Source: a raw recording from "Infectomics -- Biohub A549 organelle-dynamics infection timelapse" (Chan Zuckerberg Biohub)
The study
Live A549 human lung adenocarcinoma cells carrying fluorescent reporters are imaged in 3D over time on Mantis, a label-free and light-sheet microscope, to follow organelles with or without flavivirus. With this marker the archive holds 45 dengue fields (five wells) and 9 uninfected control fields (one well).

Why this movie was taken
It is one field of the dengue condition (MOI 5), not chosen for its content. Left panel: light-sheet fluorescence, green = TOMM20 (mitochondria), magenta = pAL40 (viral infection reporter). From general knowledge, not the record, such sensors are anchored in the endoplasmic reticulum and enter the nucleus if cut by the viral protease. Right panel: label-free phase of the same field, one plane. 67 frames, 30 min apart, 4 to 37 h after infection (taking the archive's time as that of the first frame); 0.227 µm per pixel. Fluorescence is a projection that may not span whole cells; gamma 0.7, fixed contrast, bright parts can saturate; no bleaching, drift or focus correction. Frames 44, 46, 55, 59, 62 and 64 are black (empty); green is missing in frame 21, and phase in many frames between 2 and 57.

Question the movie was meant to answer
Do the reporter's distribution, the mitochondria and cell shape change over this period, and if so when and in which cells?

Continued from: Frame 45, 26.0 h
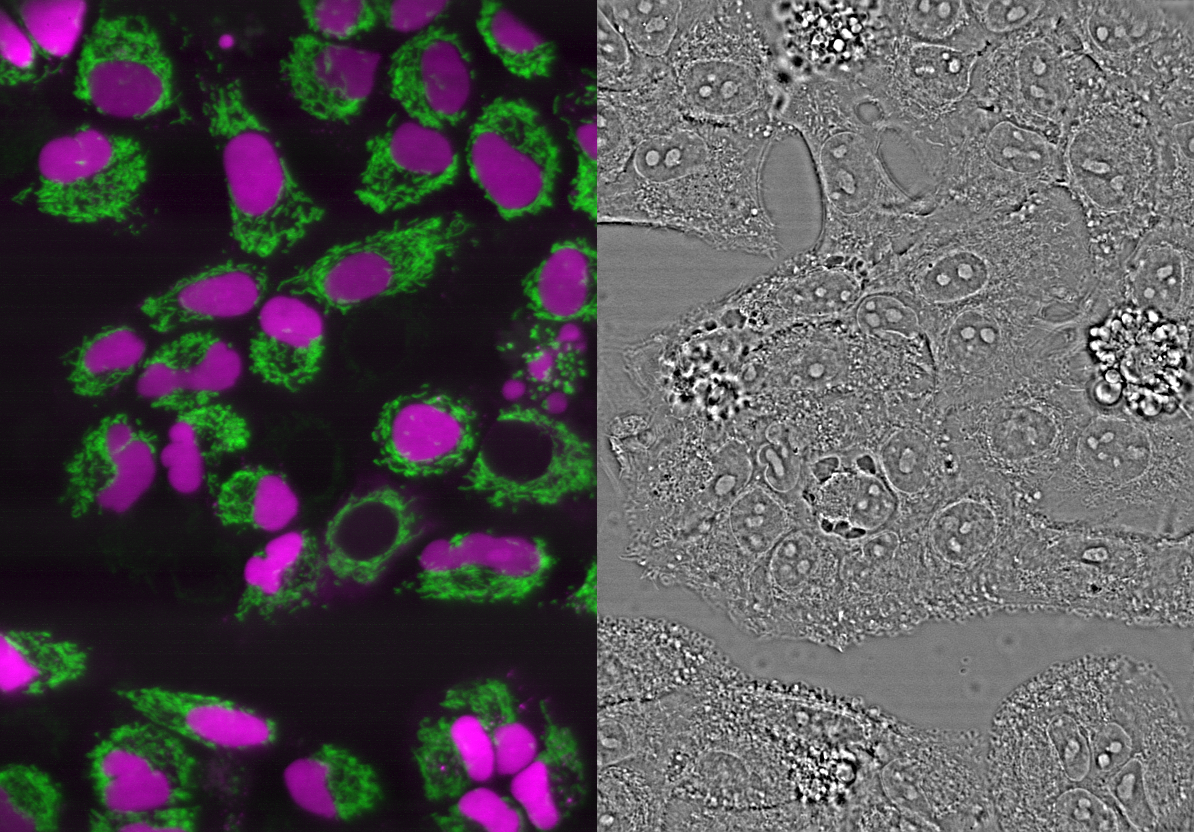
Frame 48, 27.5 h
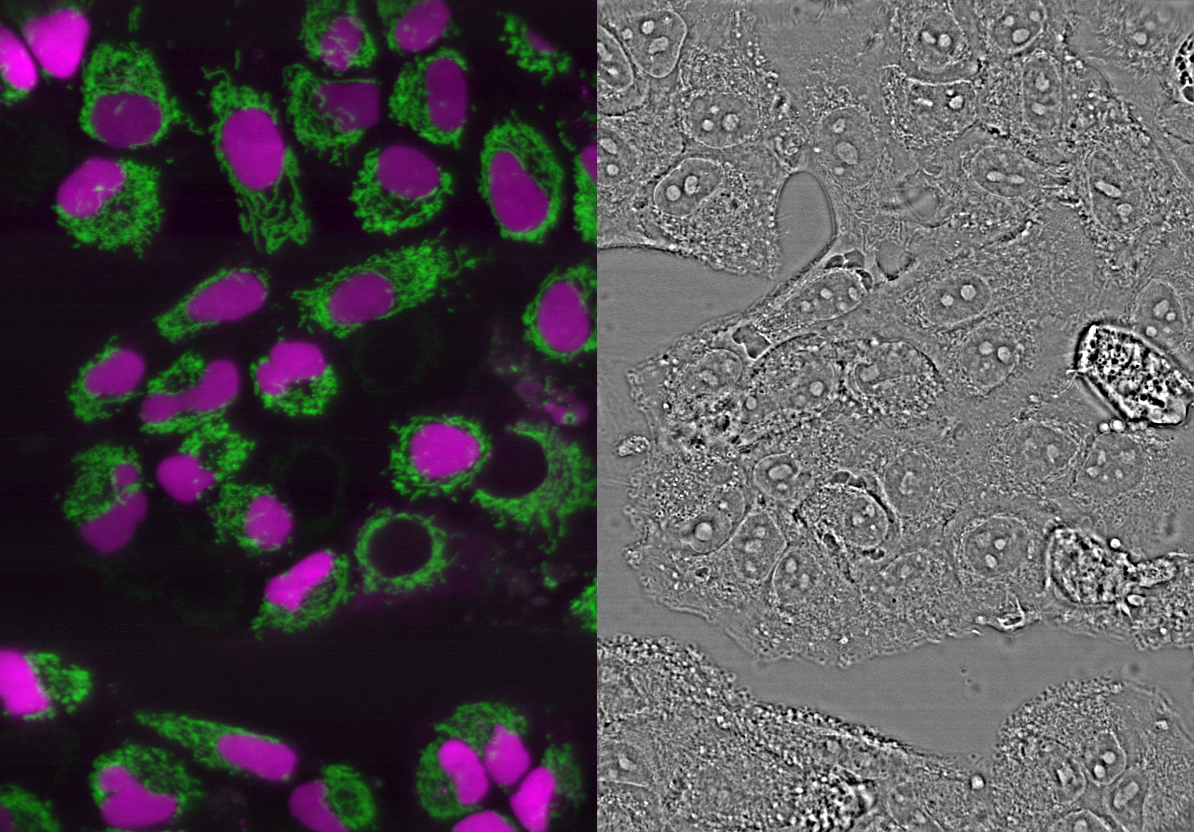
Another pAL40-filled cell dies. The large cell beside the lower reporter-excluding cell is flat at 26 h, with tubular mitochondria and one lobed, filled nucleus; by 27 h it is a shrunken, rough mass in phase, with little reporter and only a patch of TOMM20, and by 27.5 h both labels are nearly gone. Such rapid reporter loss probably means its membranes became leaky, by lysis or late apoptosis; the intermediate steps were not captured.

The blebbed corpse at the right takes a similar path: its globules collapse into an angular remnant and its labels fade, which fits secondary necrosis.

Both excluding cells survive beside these deaths. The lower one has faint cytoplasmic pAL40, so it expresses the reporter but keeps it out of its nucleus. Survival thus tracks low nuclear signal in these two, but most filled cells also survive with tubular networks. A lobed nucleus in the left-central group rounds up into a compact form, further evidence that lobing is reversible and not a step toward death.

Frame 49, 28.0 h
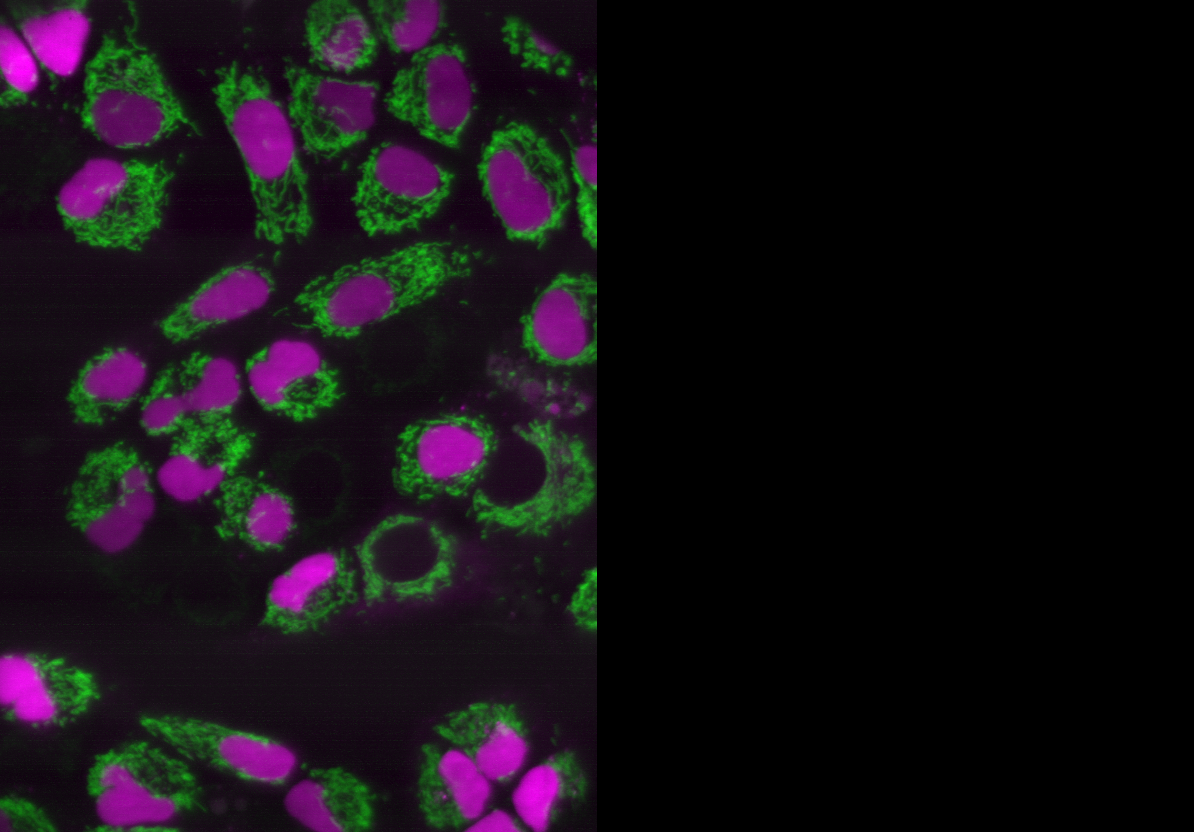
Three neighbouring left-central cells indent their nuclei again, so lobing here goes in both directions. In one, a nucleus that was compact at 27.5 h now has a side lobe beneath its TOMM20 cluster. Next to it, the bridge between two pAL40-filled lobes has narrowed, and the third nucleus has a deeper notch around its mitochondria. pAL40 still fills the lobes smoothly, without the blebbed globules of the earlier apoptotic cell, so this looks like bending of intact, soft nuclei. Microtubule-based forces around a centrosome remain a plausible cause, but neither is labelled, and a shift in sampled depth could exaggerate a thin neck.

No additional labelled cell clearly dies over this half hour, so the losses since 24 h are not an accelerating wave. Both excluding cells keep dark nuclei inside dense mitochondrial networks. Most filled cells also retain tubular mitochondria, though some tubules look shorter around the rounded, brightly filled nucleus beside them; sharper sampling could explain that. Phase is missing, so cell shape cannot be checked.

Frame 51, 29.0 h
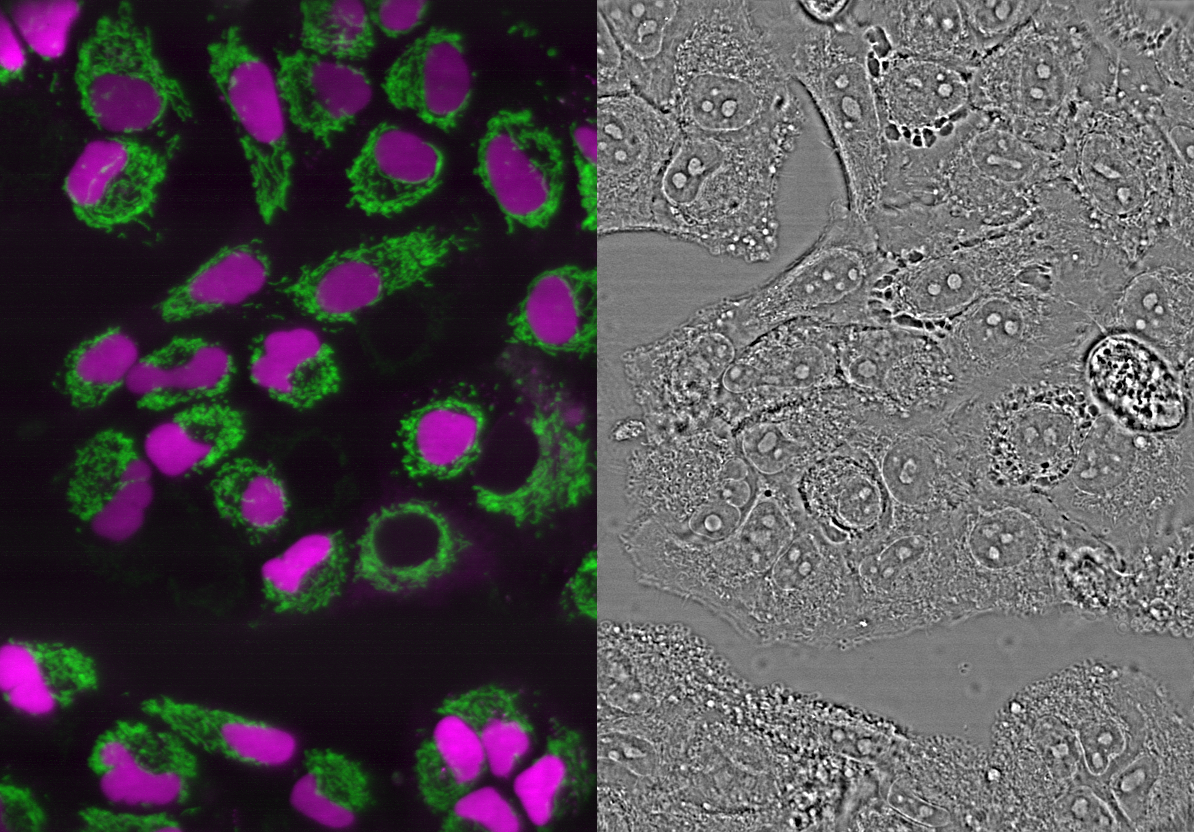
The left-central cells are now relaxing the nuclear indentations they had just deepened. The narrow bridge at 28 h widens by 28.5 h, and by 29 h one bent nucleus joins both lobes, smoothly filled with pAL40 and bordered by TOMM20 tubules. The neighbour below has a shallower notch. This supports reversible bending of intact nuclei, with pulling forces probably easing.

Near the upper right edge, a cell loses nearly all TOMM20 and pAL40 signal, but it is probably just passing out of the imaged depth: since 26 h its filled nucleus has been trimmed away along one slanting edge, phase at 27 and 27.5 h still showed an intact nucleus with nucleoli there, and no blebs or corpse mark the place now.

Returned phase shows that most filled cells are flat with nucleoli. Several, including the brightly filled one beside the upper excluding cell, have beaded dark spaces around their margins, which only one small left-central cell showed clearly at 26 h. These may be gaps where cells pull from neighbours, or peripheral vacuoles; similar neighbours lack them. Both excluding cells keep dark nuclei and ordinary nucleoli, beside refractile corpses.

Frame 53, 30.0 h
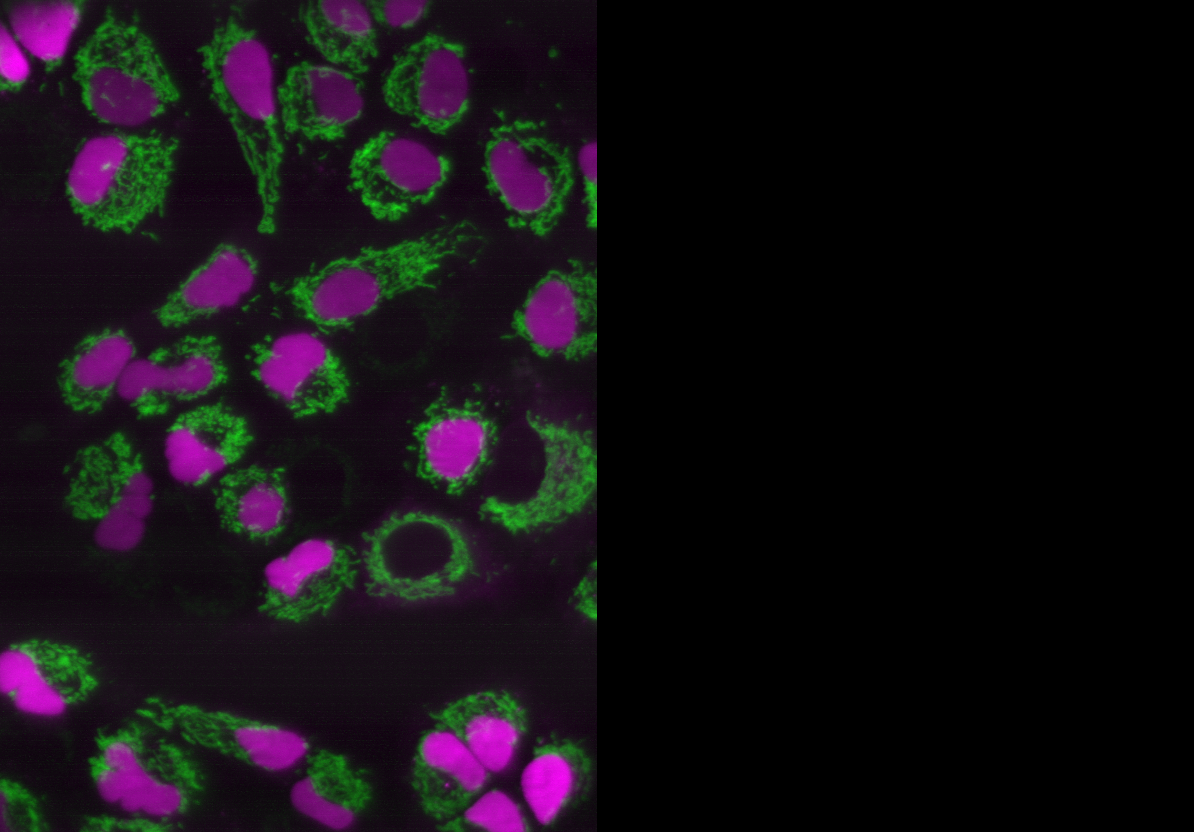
More A549 cells are developing the beaded margins noted at 29 h, and one onset is now visible. A cell near the right edge has only faint beading in phase at 29 h, but by 29.5 h a nearly complete beaded ring surrounds it, crossed by fine strands toward its neighbour. That favours partial retraction from tethered neighbours, although swelling peripheral vacuoles could look similar. Its nucleus keeps pAL40, and its TOMM20 network looks looser by 30 h. The small left-central cell's dark rim weakens by 29.5 h, so the change may not be one-way or lethal. With phase missing at 30 h, its course is unknown.

The brightly filled cell beside the upper excluding cell has a beaded margin at 29.5 h, and by 30 h shows short TOMM20 rods projecting outward, compatible with local fragmentation or sharper sampling. In the lower-right cluster, the right-hand nucleus moves away from the upper pair, again favouring at least partly separate cells. No new labelled cell dies, and both excluding cells keep dark nuclei.

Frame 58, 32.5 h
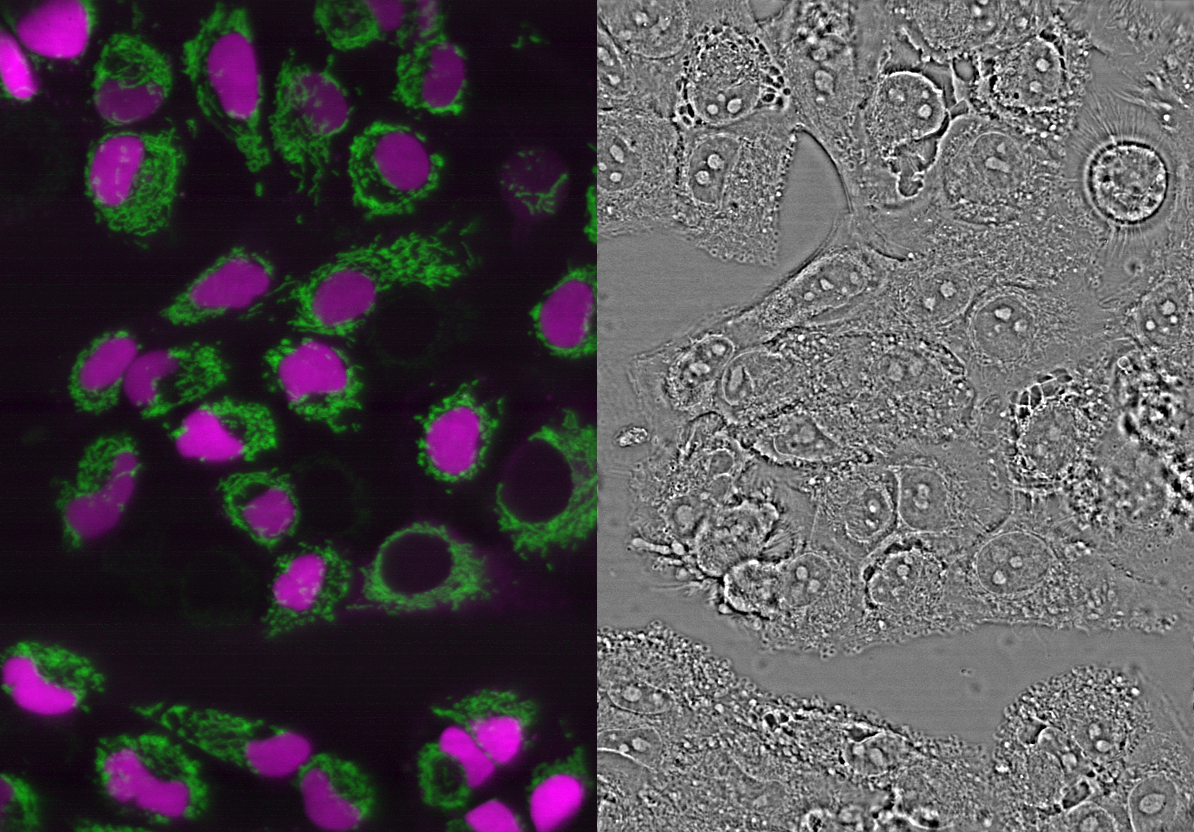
The cell near the right edge that gained a beaded margin at 29.5 h now enters mitosis, so pAL40-filled cells can still start dividing this late, even after some of their neighbours have died. Its nucleus is filled and increasingly indented to 30.5 h. By 31.5 h the reporter has dispersed through the cell, as at earlier envelope breakdowns, leaving only sparse TOMM20 tubules in view. At 32.5 h phase shows a smooth sphere held by radiating retraction fibres, without the blebs of the earlier apoptotic cell. Its beads and the strands crossing them were therefore probably an early retraction from neighbours, at least in this cell. No daughters have appeared after at least an hour, longer than several earlier divisions took, so a mitotic delay is possible; dengue, light exposure or normal variation could each explain it.

The brightly filled cell beside the upper excluding cell keeps its beaded margin, nucleus and TOMM20 network, so beading is not rapidly lethal. The elongated upper-left cell draws in its mitochondrial tail, probably by retracting. In the left-central pair, the right-hand nucleus loses a lobe and becomes compact, again reversibly. Both excluding cells keep dark nuclei.

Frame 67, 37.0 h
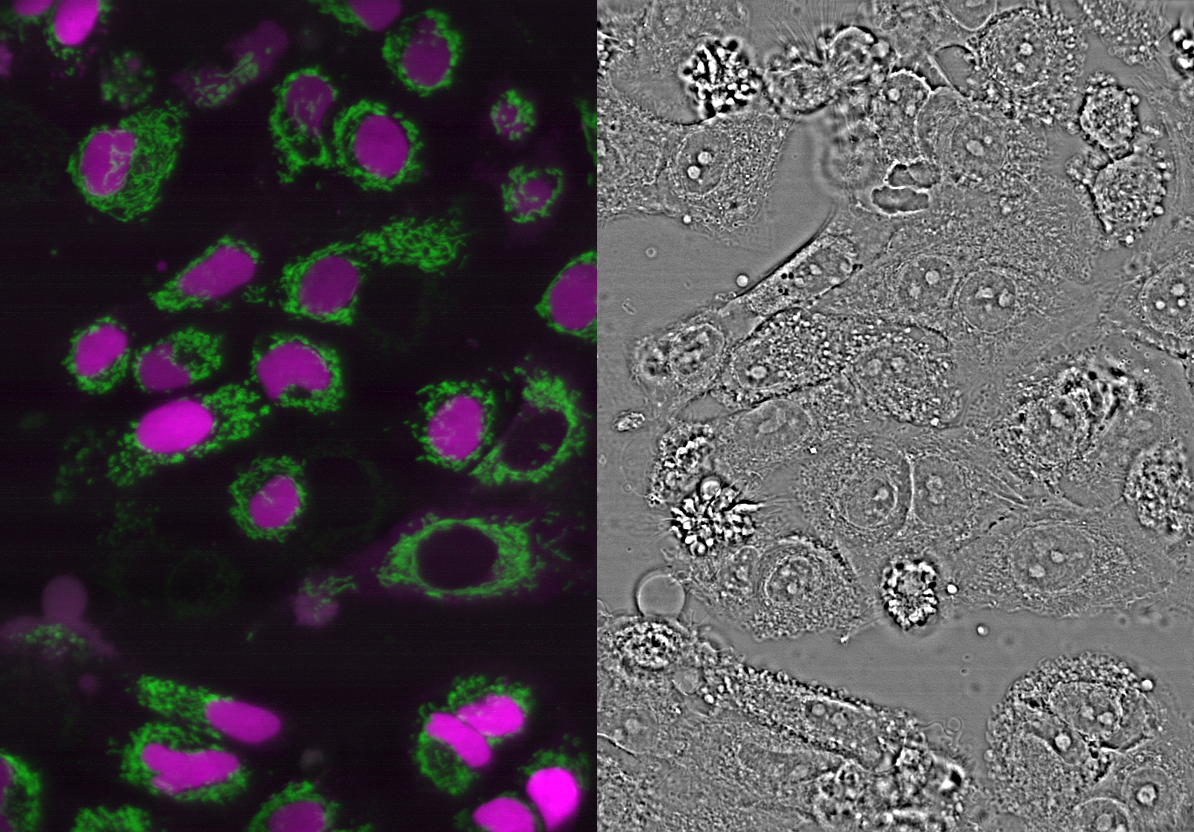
Death of pAL40-filled cells resumes, yet others still divide. The upper right cell shows a probable metaphase plate at 34 h, remains round at 36 h, blebs strongly at 36.5 h and becomes two daughters with reporter-filled nuclei by 37 h, so it spent at least 4.5 h in mitosis. The elongated upper-left cell is quicker: its nucleus is filled at 36 h, it is a sphere with a chromosome plate at 36.5 h, and it is splitting at 37 h.

A lobed left-central cell loses its reporter by 33.5 h. By 35 h an upper-left cell with a beaded margin has collapsed into blebs and a bottom-edge nucleus has condensed, suggesting apoptosis. The lower-left cell instead leaks nuclear reporter from 35 h and by 36 h has a large balloon as its mitochondria fragment, which fits lytic swelling. The cell beside the lower excluder blebs at 36.5 h and is a refractile ball at 37 h with little reporter, most likely apoptosis. Beading has now preceded one death and one mitosis and persists in the cell beside the upper excluder, so it does not by itself signal dying.

Both excluders persist with dark nuclei; the upper one contracted near 35 h and returned smaller, so it may have divided. Death falls mainly on filled cells, but a nearly unlabelled cell also blebs and condenses by 36.5 h, and many filled cells survive with intact networks.

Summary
A549 cells spread tubular mitochondria (TOMM20) around the nucleus and carry pAL40, which probably stays at the ER until a protease frees it. At 4 h pAL40 was mostly outside nuclei. From about 7.5 to 9 h many nuclei filled, and by 19.5 h nearly all labelled cells had filled nuclei and little cytoplasmic signal. A second dengue well did the same on the same schedule, while nuclei in three uninfected fields stayed dark to 37 h, so the switch depends on the dengue condition and fits protease cleavage. In filled cells the reporter dispersed at mitosis and returned to daughter nuclei, so it behaved as soluble protein, and filling did not stop division, even at 37 h. Mitochondria stayed largely tubular and interphase cells flat for many hours, while some nuclei bent into lobes and relaxed. Scattered deaths began around 24 to 26 h and resumed from about 33.5 h, through blebbing, condensation or ballooning, with mitochondrial breakup in at least some. Two labelled cells kept dark nuclei at each check. At 37 h many filled cells still had intact networks, so nuclear entry preceded death by many hours where death occurred.

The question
Largely answered for the reporter, partly for the rest. Nuclei are mostly dark at 4 h, many are filled at 9 h, and nearly all labelled ones are at 19.5 h, except two cells still dark at 37 h. Across labelled areas, the pixel correlation between pAL40 and TOMM20 falls from 0.52 at 4 h to about zero near 11 h and -0.50 at 22 h; in three uninfected fields it stays between 0.33 and 0.61. Spontaneous leakage or light damage alone therefore cannot explain filling, although infection could also loosen the nuclear barrier, since dengue protease is reported to cleave nucleoporins (PMC7354628). Mitochondria show no general early change, despite reported mitofusin cleavage by the same protease (PMC4696832); they fragment in particular dividing or dying cells, such as the blebbing cell at 26 h and the ballooning one at 36 h. Mitotic rounding occurs throughout; dark or beaded margins appear in one cell by 26 h and several by 29 h, and death-related collapse from about 24 to 26 h. About ten labelled cells die here, against a few corpses per uninfected field, which suggests but does not prove a viral cause: the controls share one well, and missing phase and empty frames hide several onsets.

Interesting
1. Nuclei repeatedly fold around mitochondrial clusters and relax (13.5 to 32.5 h), most strikingly in daughters of the 12.5 and 15.5 h divisions. Centrosome-centred microtubule forces on soft nuclei, or uneven nuclear rebuilding after mitosis, could explain this. I am confident of the reversibility, not the cause; uninfected fields also contain some indented or multiple nuclei. Labelling centrosomes and lamins, briefly depolymerising microtubules, and counting lobes in control wells would test it.

2. The two reporter-excluding cells outlast many filled neighbours, and the lower one is much more spread at 37 h than at 27.5 h, perhaps into vacated space. A second dengue well holds a similar patch of adjoining excluders. They may be uninfected, resistant or poor at cleavage. Exclusion is clear, but so few cells cannot establish protection. Staining the same cells for NS3 and double-stranded RNA, and tracking survival across fields, would help.

3. One filled cell spends at least 4.5 h in mitosis before becoming two daughters with filled nuclei at 37 h, whereas earlier divisions, and another filled cell at 36 to 37 h, often took about an hour. Infection, light stress or spindle error could cause this. The delay is fairly certain, its cause and the daughters' fate are not. Chromosome labelling, longer imaging and reduced light in infected and control wells would separate these.

